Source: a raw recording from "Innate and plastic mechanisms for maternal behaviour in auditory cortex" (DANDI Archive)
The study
The authors image calcium in excitatory or inhibitory neurons of the auditory cortex of female mice during pure tones, recorded pup distress calls and calls morphed to be faster or slower. They ask how much of the cortex's sensitivity to pup calls is innate, and how experience with pups and oxytocin shape it.

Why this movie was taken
Mouse NV119 (C57BL/6) is a pup-naive virgin female, never co-housed with pups, a control for hearing calls under the microscope on three consecutive days. This is day 1, with pure tones in half-octave steps; sound times are not stored. In vivo two-photon imaging of a calcium indicator (type not recorded) in excitatory neurons; a cell brightens as calcium rises with firing. One grey panel, 232 frames, about 0.26 s apart, 0 to 59.14 s, an excerpt (raw frames 101-334 of 1450). Running mean of 3 frames (0.8 s), light smoothing, fixed contrast; brief events are blurred. No motion or bleaching correction. Scale not recorded; the picture may be rotated or mirrored.

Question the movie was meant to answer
Do excitatory neurons in this naive control change in brightness while tones are played, and if so which cells and when? Without sound times, changes cannot be tied to individual tones.

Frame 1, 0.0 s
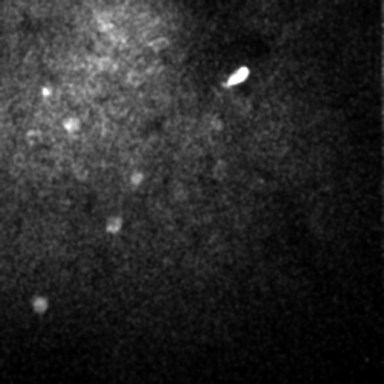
Excitatory neurons of the auditory cortex turn sound-driven input, relayed from the thalamus and shaped by local inhibition, into firing. Each spike opens voltage-gated calcium channels, and the indicator brightens as calcium enters, then dims as calcium is cleared; with virus-delivered GCaMP6s, half of the signal has been reported lost in about 0.5 to 1.8 s (PMC4177405). In awake rats, a sound drives strong firing in fewer than 5% of auditory cortical neurons at any instant, and many stay silent (PMC2214813). Here half-octave tones probe baseline responses in a virgin female without pup experience.

At the outset most of the population looks quiet. Only about half a dozen cell bodies stand clear of the diffuse glow of neuropil, the mesh of labelled dendrites and axons, which is strongest in one corner and fades away from it, probably through uneven expression or optical access. A few faint ring-shaped somata show indicator in the cytoplasm and little in the nucleus, the usual healthy pattern. The rounder, filled cells may hold more indicator or more calcium after recent firing; one frame cannot separate these. The elongated, saturated cell with a tapering process could likewise be loaded with calcium, or express very strongly, or not be a neuron, and clipping would hide any further rise. The dark patch beside it is probably a blood vessel, which lacks indicator and shadows tissue below.

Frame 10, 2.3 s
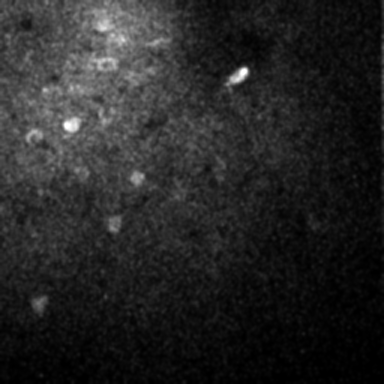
Several neurons are probably clearing calcium after firing just before the excerpt began. The lowest soma loses about a third of its contrast within two seconds, the soma beneath the round cell falls more unevenly, the elongated cell starts to come out of saturation, and the small bright spot drops to less than half. Each fades in place and at its own pace, as expected if spikes have stopped and pumps and buffers are removing calcium.

A change of imaging depth is a poor explanation. The fine pattern of ring-shaped somata, dark gaps and neuropil stays the same, and the tissue moves sideways by less than about a tenth of a soma's width. The ring near the edge and the round cell do seem to change outline, but by no more than photon noise would produce in dim cells.

The filled soma near the edge ring brightens slightly, so it may have begun to fire. A faint soma in the sparsely labelled region also peaks near 0.5 s and dims, a possible small calcium transient.

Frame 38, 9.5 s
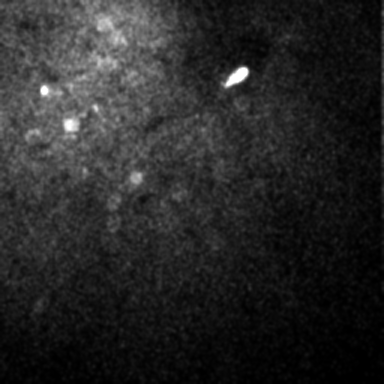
One pyramidal-type neuron fires a burst that begins near 4.6 s. Its soma, beside the steady round cell, goes from undetectable to its peak within about 0.8 s, together with a straight process reaching toward the bright neuropil. In cortical pyramidal neurons, calcium rises in soma and apical trunk are usually coupled, partly because spikes travel back into the dendrite (PMC6974354), which would light both compartments together. The process is lost by about 7 s, while the soma halves its signal in about 2.3 s and is a faint ring by 9.5 s, as expected when calcium is cleared, faster in a thin dendrite. The round cell next to it does not follow, and the surrounding tissue pattern is unchanged, so the neuron has not simply moved into view. The trigger, tone or spontaneous input, is unknown.

Other cells act on their own schedules. The filled soma peaks near 4.4 s, roughly half again above its usual level, then recovers. The elongated cell steps up near 6.1 s and again near 8.7 s, and the small bright spot rises from about 8 s to a peak at 9.5 s, each probably a fresh calcium entry. The lowest soma completes its fade by about 8 s, a slow clearance.

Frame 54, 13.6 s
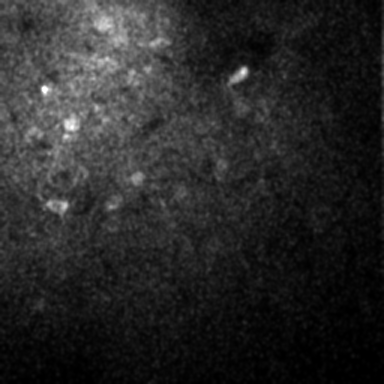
A second pyramidal-type neuron fires near the end of this interval. Its soma, on the bright-neuropil side of the steady round cell, begins to rise near 12.5 s and by 13.3 s is a clear triangular body with short processes. Fine, curved processes above it brighten at the same time, so they are probably its own dendrites filling with calcium. Neither the round cell nor the texture of the neuropil changes with it, which argues against the neuron drifting into view.

Other calcium events precede it. The compact structure beneath the filled soma rises from about 10.2 s, peaks near 11.3 s and halves within about 1.5 s, while a thin process nearby lights and fades with it; they probably belong to one neuron or share an input. A process at the very edge of the field, in the bright neuropil, peaks near 10.3 s. The small bright spot fades by about 12 s and then rises again, a second event of its own. A pale soma beyond the round cell shows a small, brief rise near 12.8 s, and the neuron beside the round cell starts to brighten again at 13.6 s.

The elongated cell dims smoothly from 9.5 s and leaves saturation, as slow calcium clearance would produce.

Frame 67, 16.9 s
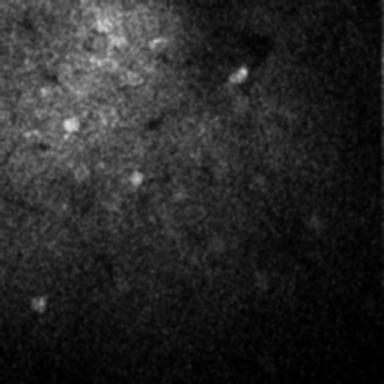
The lowest neuron fires a clear burst. Its soma starts to rise near 13.8 s, is bright by 14.6 s and peaks at about 15.1 s with a thin process beneath it, then loses half its signal in about 1.3 s and dims more slowly through 16.9 s. A fast rise and slower fall in a stationary soma is the signature of spikes followed by calcium clearance.

The triangular neuron shows the falling side of the same sequence. Its soma halves in about 2 s and its fine processes fade with it, leaving only a faint trace by the end of the interval. The neuron beside the round cell fires again on a smaller scale: its signal peaks near 14.1 s, at about half its earlier burst, and then fades. Three neurons therefore become active within about two seconds, which could reflect a shared input or chance.

The small bright spot dims after its own peak near 13.8 s. A faint soma in the sparse region rises near 15.4 s. The ring-shaped soma at the edge and the round cell stay at their level, and the tissue between the active cells keeps its pattern, so these changes do not come from a moving plane.

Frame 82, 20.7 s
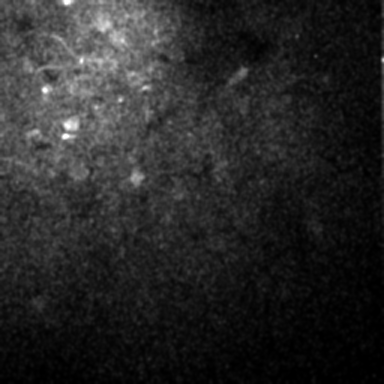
Dendrites or axons in the bright neuropil probably take up calcium together between 20.0 and 20.7 s. Two curved processes, several short segments and a process at the edge of the field light up within about half a second, and the compact structure beneath the filled soma starts to rise with them. Their parent somata are probably outside the plane. The ring-shaped somata and dark, vessel-like gaps between the processes keep their arrangement, so the plane has not moved to a different level. Shared input or spikes spreading back through a dendritic tree could explain the synchrony, and the frames cannot separate these. Very small profiles are the most sensitive to depth movements of a few micrometres (PMC7318612), so single puncta remain less secure than the long processes.

Earlier, the small bright spot fires its own event near 17.7 s, at about the same time as a punctum in the neuropil. The sparse-region soma that rose at 15.4 s brightens again to a peak near 18.9 s. The filled soma changes little.

The lowest soma fades steadily over four seconds as calcium is cleared after its burst, and the elongated cell also keeps dimming, in step only because both are silent.

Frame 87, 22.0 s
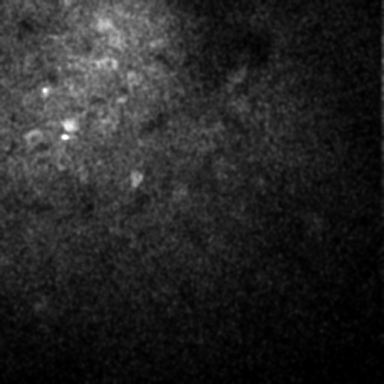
The calcium event in the dendrites or axons of the bright neuropil peaks and is cleared. The two curved processes and the short segments reach their maximum at about 21.0 to 21.5 s and lose half their signal within about 0.5 to 1 s, faster than somata do, as expected for thin processes with much membrane for little volume. The compact structure beneath the filled soma peaks at 21.5 s and the small bright spot near 21.2 s, and both begin to fall, so several compartments were active in the same second.

The somata around them do not take part. The round cell and the ring near the edge stay at their usual level, and their changing outlines are no larger than photon noise. The dark gaps and ring-shaped cells of the neuropil stay in place, which means the processes brightened where they lie and were not carried into view. The filled soma stays bright throughout.

At the end of the interval, the soma beside the presumed vessel starts to brighten from near-invisibility, a possible new transient.

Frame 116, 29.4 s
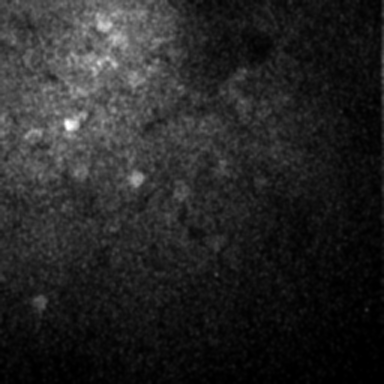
After a small burst the imaged population goes almost silent for several seconds. A lobed soma near the presumed vessel peaks at about 22.8 s and fades again within about a second, a brief calcium transient in a neuron that had looked empty. The small bright spot and the compact structure beneath the filled soma fall from their peaks near 21 s and are mostly cleared by 24 s; the spot keeps a slow tail with one small bump near 26 s.

From about 24 to 28 s few cells change. The elongated cell sits at its lowest level, the lowest soma is a faint smudge, and the filled soma, round cell and pale ring-shaped somata hold steady. This quiet stretch fits a sparse network, in which most neurons fire rarely, though tones may have been played without driving these cells.

The lowest neuron then begins to fire again. It rises from about 28.4 s to roughly twice its resting contrast by 29.4 s, a weaker event than its burst near 15 s. No shift in the surrounding tissue accompanies it, so fresh calcium entry is the likelier reading.

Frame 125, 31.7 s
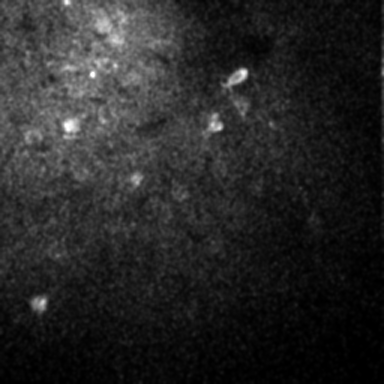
Several neurons fire within about one second, the most coordinated somatic activity so far. The lobed soma beside the presumed vessel starts to rise near 30.5 s and peaks at 31.5 s; the lowest neuron climbs steeply from about 30.7 s to a peak at 31.5 s; the elongated cell follows abruptly from 31.2 s; and the triangular soma next to it and a faint soma in the sparse region brighten too. The edge-of-field process in the neuropil rises near 30.5 s. A common input, such as a tone, or a spontaneous network event could recruit them together, and without sound times neither can be chosen. The round cell, the filled soma and the pale rings do not join, and the tissue pattern is unchanged, so the shared timing is not tissue motion.

Just before this, two puncta in the bright neuropil flare at 29.7 to 30.2 s and are nearly gone by 31 s, too brief for a soma but suited to a thin dendrite or axon.

The elongated cell now has a bright rim, darker centre and tapering process, probably cytoplasm around a nucleus with less signal. A cell that brightens this fast is alive and active, although its type remains uncertain.

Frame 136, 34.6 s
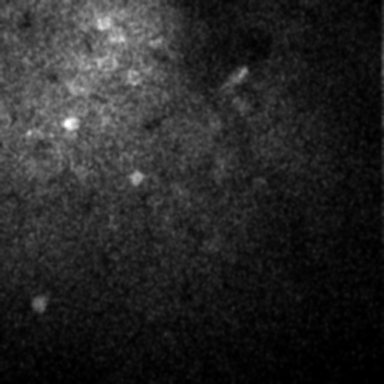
The neurons that fired near 31 s are now clearing calcium. The lobed soma loses half its signal in about 1.5 s and is almost gone by 34.6 s. The elongated cell peaks at 32.0 s, then falls to half in about the same time, and its rim and centre even out as it dims. The lowest neuron fades more slowly, halving in nearly 3 s. The triangular soma beside the elongated cell fades with them. The cells start together but end at different times, as expected if each had its own number of spikes and its own calcium buffering; one movement of the plane would not give each cell a different decay.

A bright punctum in the neuropil peaks at 32.0 to 32.3 s and has faded by about 33 s, and another nearby flickers briefly at 32.8 s. These are probably small dendritic or axonal profiles with their own transients.

The round cell and filled soma stay at their usual level, and the faint ring-shaped somata between the puncta stay where they were. No neuron starts a clear new burst in this interval.

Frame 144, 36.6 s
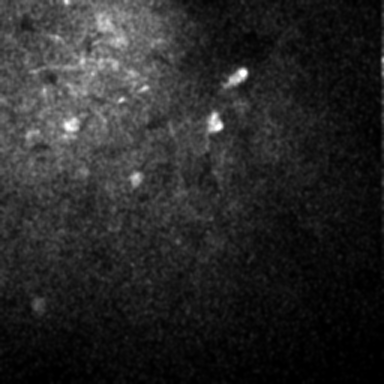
The lobed neuron beside the presumed vessel fires its strongest burst yet. Its soma begins to rise near 35.3 s and is brilliant by 36.4 s, with a thin process beneath it, as calcium fills soma and dendrite. The elongated cell starts to rise at about 36.1 s, so the two cells are recruited in the same order as near 31 s. That repeat suggests a shared drive, though two occurrences could be chance.

In the bright neuropil, the same long curved processes and two short segments that lit up near 21 s brighten again by 36.6 s. The return of identical processes, with the ring-shaped somata and gaps around them unchanged, points to the same dendrites or axons taking up calcium again. The edge-of-field process also rises near 35.3 s, and the compact structure beneath the filled soma begins to climb at the end of the interval.

The small bright spot has a short event of its own, rising from about 34.8 s, peaking at 35.3 s and halving within a second. The lowest neuron keeps dimming, still clearing calcium after its burst near 31.5 s, and the round cell stays steady.

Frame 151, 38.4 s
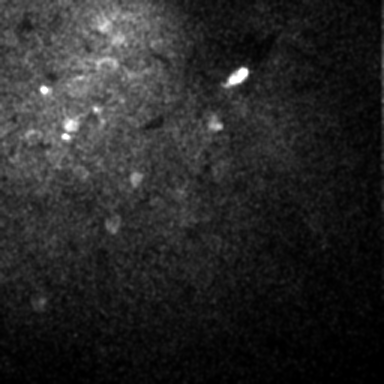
Activity passes from the processes to other compartments while the first cells clear calcium. The curved processes and short segments peak near 36.9 s and halve within about a second. The compact structure beneath the filled soma peaks at 37.4 s, and the thin process that had lit with it near 11 s brightens with it again; the repeated pairing supports one shared neuron or input. The elongated cell saturates from about 37 s, so its true peak is hidden.

The lobed neuron loses half its signal in about 2 s after 36.4 s, and its lower process fades sooner, the expected order for calcium clearance in a soma and a thin dendrite. Its two lobes dim unequally, so it may be two overlapping profiles.

The soma beneath the round cell, which was fading from a bright state when the excerpt began, fires afresh: it rises from about 37.9 s and is clear at 38.4 s with a darker centre, probably a nucleus with less signal. The small bright spot starts to climb at the same time. The surrounding tissue keeps its pattern, so these are new calcium entries, not a return to an earlier depth.

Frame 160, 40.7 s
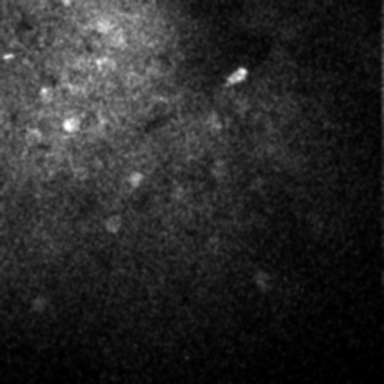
A neuron in the dim, sparsely labelled region far from the bright neuropil fires. Its soma is absent at 38.4 s, rises from about 38.9 s, is strongest near 39.9 s and dimmer by 40.7 s. A rise within about a second, then a slower fall in place, suits a burst and calcium clearance. A short, bright segment at the far edge of the neuropil, probably a dendrite or axon, rises from the same moment, peaks near 40.2 s and has begun to fade by 40.7 s. The two lie far apart, so they probably share an input or timing by chance and are not parts of one small cell.

Elsewhere, cells that were active before are clearing calcium. The compact structure beneath the filled soma is gone by 40.5 s, the small bright spot falls after its peak near 38.9 s, the elongated cell leaves saturation, and the lobed neuron and the soma beneath the round cell keep fading. The lowest neuron reaches its minimum near 40.2 s. These declines have different rates and the cells do not move, which fits separate clearances and not drift.

The filled soma varies only slightly, with no clear transient.

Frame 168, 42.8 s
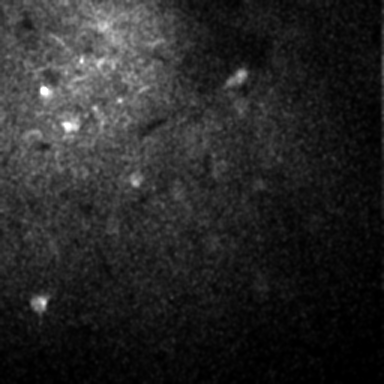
The lowest neuron fires in two steps. Its soma rises from its minimum to about half its later peak by 41.5 to 42.0 s, pauses, then climbs quickly from about 42.2 s to a brilliant body with a thin process beneath it by 42.8 s, as calcium fills soma and dendrite. Two groups of spikes, the second adding to calcium left by the first, would produce this staircase.

The same curved processes and short segments in the bright neuropil light up a third time. They rise from about 41.5 s, peak near 42.2 to 42.5 s and start to fade. Their reappearance in the same places, among unchanged ring-shaped somata, means these dendrites or axons repeatedly take up calcium together. The lowest neuron was clearing calcium on the two earlier occasions, so it does not simply share their drive.

The small bright spot climbs again from about 41.2 s. The sparse-region neuron clears calcium, halving in about 1.3 s after its 39.9 s peak, and the elongated cell and the soma beneath the round cell also keep dimming, each after its own earlier event.

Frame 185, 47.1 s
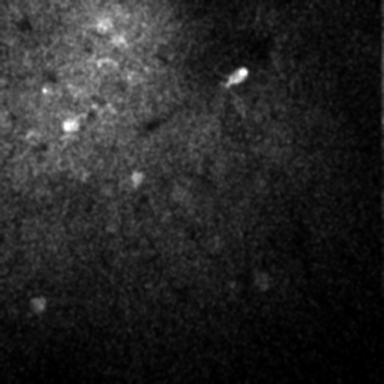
The lowest neuron clears calcium after its burst. Its thin lower process fades first, by about 44 s, then the soma dims from its peak at 43.0 s to about half after 3.1 s. Its neighbours and the ring-shaped soma at the edge do not change with it. The decline is slower than after its burst near 15 s, and small shoulders on it suggest that spikes continued for a while.

The sparse-region neuron fires again, twice. It rises to a second, smaller peak near 44.3 s, dims by about 46 s, and rises once more to a peak near 46.6 s. Repeated transients in the same soma show an intermittently active cell.

The small bright spot stays high from about 43 to 45 s, with more than one rise, then falls as its calcium is cleared. The processes in the bright neuropil are quiet by about 43.5 s. The elongated cell dims until about 46.5 s, then rises abruptly and is saturated by 47.1 s with its tapering process filled. The tissue around it is unchanged, so this is fresh calcium entry.

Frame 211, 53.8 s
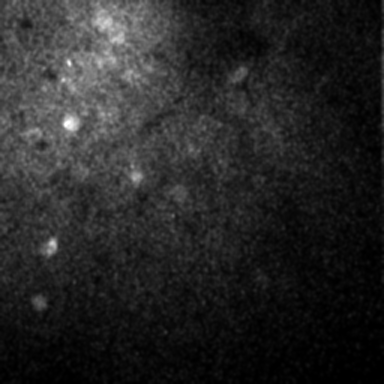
A previously silent neuron fires late in this interval. Its soma, just above the lowest neuron, is absent at 52.5 s, faint at 53.0 s and bright by 53.8 s with an uneven, pointed body, a rise of about half a second that suits a burst. The field then slips sideways slightly, but by only about a tenth of a soma's width at 53.8 s and mostly after the cell had appeared, so movement does not explain it. Two tiny puncta also appear in the neuropil above the filled soma, possibly processes with their own calcium.

The lowest neuron fires again nearly as strongly as at 43 s. Its soma rises within about half a second to a peak at 50.2 s, then halves in about 2.6 s. Before that, the sparse-region neuron shows another transient, peaking near 48.9 s and then fading.

The elongated cell peaks near 47.6 s and dims for more than five seconds to a faint oval. This is a long decay beside the other cells, as strong expression, heavy calcium buffering or lingering spikes could produce. The arched outline in the bright neuropil changes no more than photon noise.

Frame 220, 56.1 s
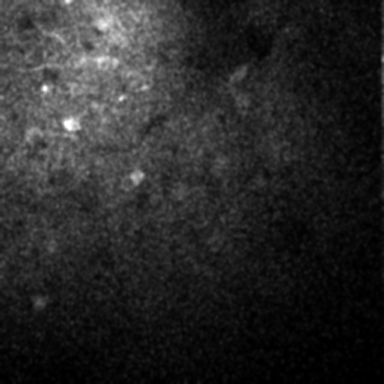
The neuron just above the lowest one clears calcium after its burst. Its soma halves within about 0.8 s of 53.8 s, then dims more slowly until it is barely visible by 56.1 s. The lowest neuron keeps dimming gradually from its own burst at 50.2 s.

The brain slips briefly sideways here, the largest movement of the minute so far. The whole pattern shifts by up to about a fifth of a soma's width near 54.3 s, returns part of the way by 54.8 s and stays slightly displaced. The ring-shaped somata and gaps travel together and remain recognisable, so the plane is essentially the same, although a small change in depth cannot be excluded. A posture change or body twitch is a possible cause; neither was recorded.

A curved soma rim in the bright neuropil brightens near 54.8 to 55.3 s and fades by about 56 s, a possible brief transient, though its overlap with the slip makes it uncertain. From about 55.0 s the familiar curved processes and short segments light up a fourth time, peaking near 55.8 s, and the small bright spot climbs. They probably belong to the same dendrites or axons as before, again taking up calcium.

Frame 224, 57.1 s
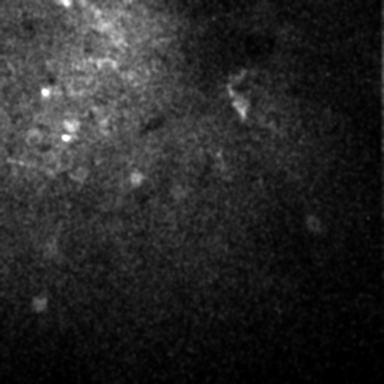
Several cells and processes take up calcium almost together, much as near 31 s but with different members. Beside the presumed vessel, a triangular soma rises from about 56.1 s to a peak at 57.1 s, joined to a thin process that fills with it, as a burst spreading through soma and dendrite would do; the oval profile above it, the elongated cell, stays faint. In the sparse region, a soma distinct from the one active after 39 s rises and peaks near 56.8 s, with a darker centre that is probably its nucleus. The edge-of-field process in the neuropil rises near 56.1 s.

The compact structure beneath the filled soma climbs from a faint line to a brilliant body from about 56.3 s, and a beaded process below the edge ring brightens with it, the pairing seen near 11 and 37 s. The short segments in the bright neuropil have faded by about 56.6 s. The lowest neuron starts to rise at 56.8 s.

The tissue recovers its sideways slip during this second, which adds small displacements. It cannot account for the selective brightening, because most ring-shaped somata and the round cell stay at their level.

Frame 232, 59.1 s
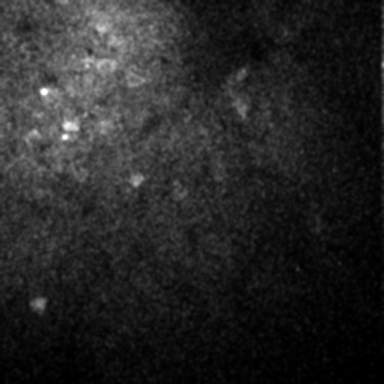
The lowest neuron fires one more clear burst before the excerpt ends. Its soma rises steeply from 56.8 s to a peak near 57.9 s, about four-fifths as strong as at 43 s, with a thin process beneath it, then dims through 59.1 s as calcium is cleared.

The other cells active in this episode follow similar courses. The triangular soma beside the presumed vessel fades after 57.1 s, leaving separate pieces visible. The sparse-region soma halves in about a second. The compact structure beneath the filled soma holds a plateau, probably partly clipped, until about 58.4 s and then falls, while the beaded process that lit with it fades sooner, as thin processes do. The small bright spot peaks near 58.3 s. The faint ring-shaped somata that seem to come and go in the bright neuropil vary no more than photon noise, and the round cell stays near its usual level.

Over the minute, about ten somata and several processes showed fast rises and slower falls in place while the tissue around them kept its pattern, so firing is the main cause of the changes. None can be tied to a particular tone.

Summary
Excitatory neurons in auditory cortex convert sound-driven input into spikes. Spikes admit calcium, which brightens the indicator until it is cleared. In this minute, about ten somata and several dendrites or axons showed fast rises and slower falls, against dozens of fainter, ring-shaped somata that stayed quiet. The imaging plane held almost still: the pattern of rings, gaps and neuropil persisted throughout, apart from a brief sideways slip of up to a fifth of a soma's width near 54 s.

The lowest neuron was clearing calcium at the start and then fired at about 15, 31.5, 43, 50 and 58 s. The neuron beside the round cell lit up with a straight process at 5.4 s and fired more weakly at 14 s. A triangular neuron with its fine processes fired at 13.3 s, the lobed neuron beside the presumed vessel at 22.8, 31.5 and 36.4 s, the soma beneath the round cell at 38.7 s, a sparse-region neuron at 39.9 s and again until 48.9 s, and the neuron just above the lowest one at 53.8 s. The same curved processes lit together near 21, 37, 42 and 56 s.

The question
Yes, for brightness: individual excitatory neurons of this naive control change, at the times above. Most clear bursts rose within about a second and lost half their signal in about 1 to 3 s, in place, while neighbours did not follow. That is how calcium entry and clearance look, and it is not how drift looks. Whether tones caused it cannot be shown, because sound times are missing. Tuning, or a naive baseline for pup calls, cannot be judged from one minute.

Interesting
1. Onsets cluster near multiples of 5.2 s. A process at the field's edge in the bright neuropil rose at about 9.7, 20.0, 30.5, 35.3, 40.7, 51.2 and 56.1 s, and several cells started close to these times. A regularly repeated tone could impose such a beat. Confidence is low to moderate: the interval was found by searching and weakens when nearby simultaneous events are merged. A similar interval was only borderline in another naive mouse hearing half-octave tones, and another tone recording from this mouse favoured about 6.5 s. The stored sound log would decide.

2. The lowest neuron fired at least five times in a minute when most others were silent. In awake rats, a few auditory cortical neurons are very active while most stay quiet (PMC2214813). It may be spontaneously active, or tuned to several of the tones. Confidence is high that it fired, low about why. Trials sorted by tone, with silent trials, would test this.

3. The elongated cell beside the presumed vessel rises abruptly but can take 3 to 4 s to lose half its signal, partly because its peaks are clipped. It could be a strongly expressing neuron, whose indicator buffers calcium, or another cell type. Confidence in its identity is low. Unclipped imaging, a depth stack and later staining for neuronal and vascular markers would decide.

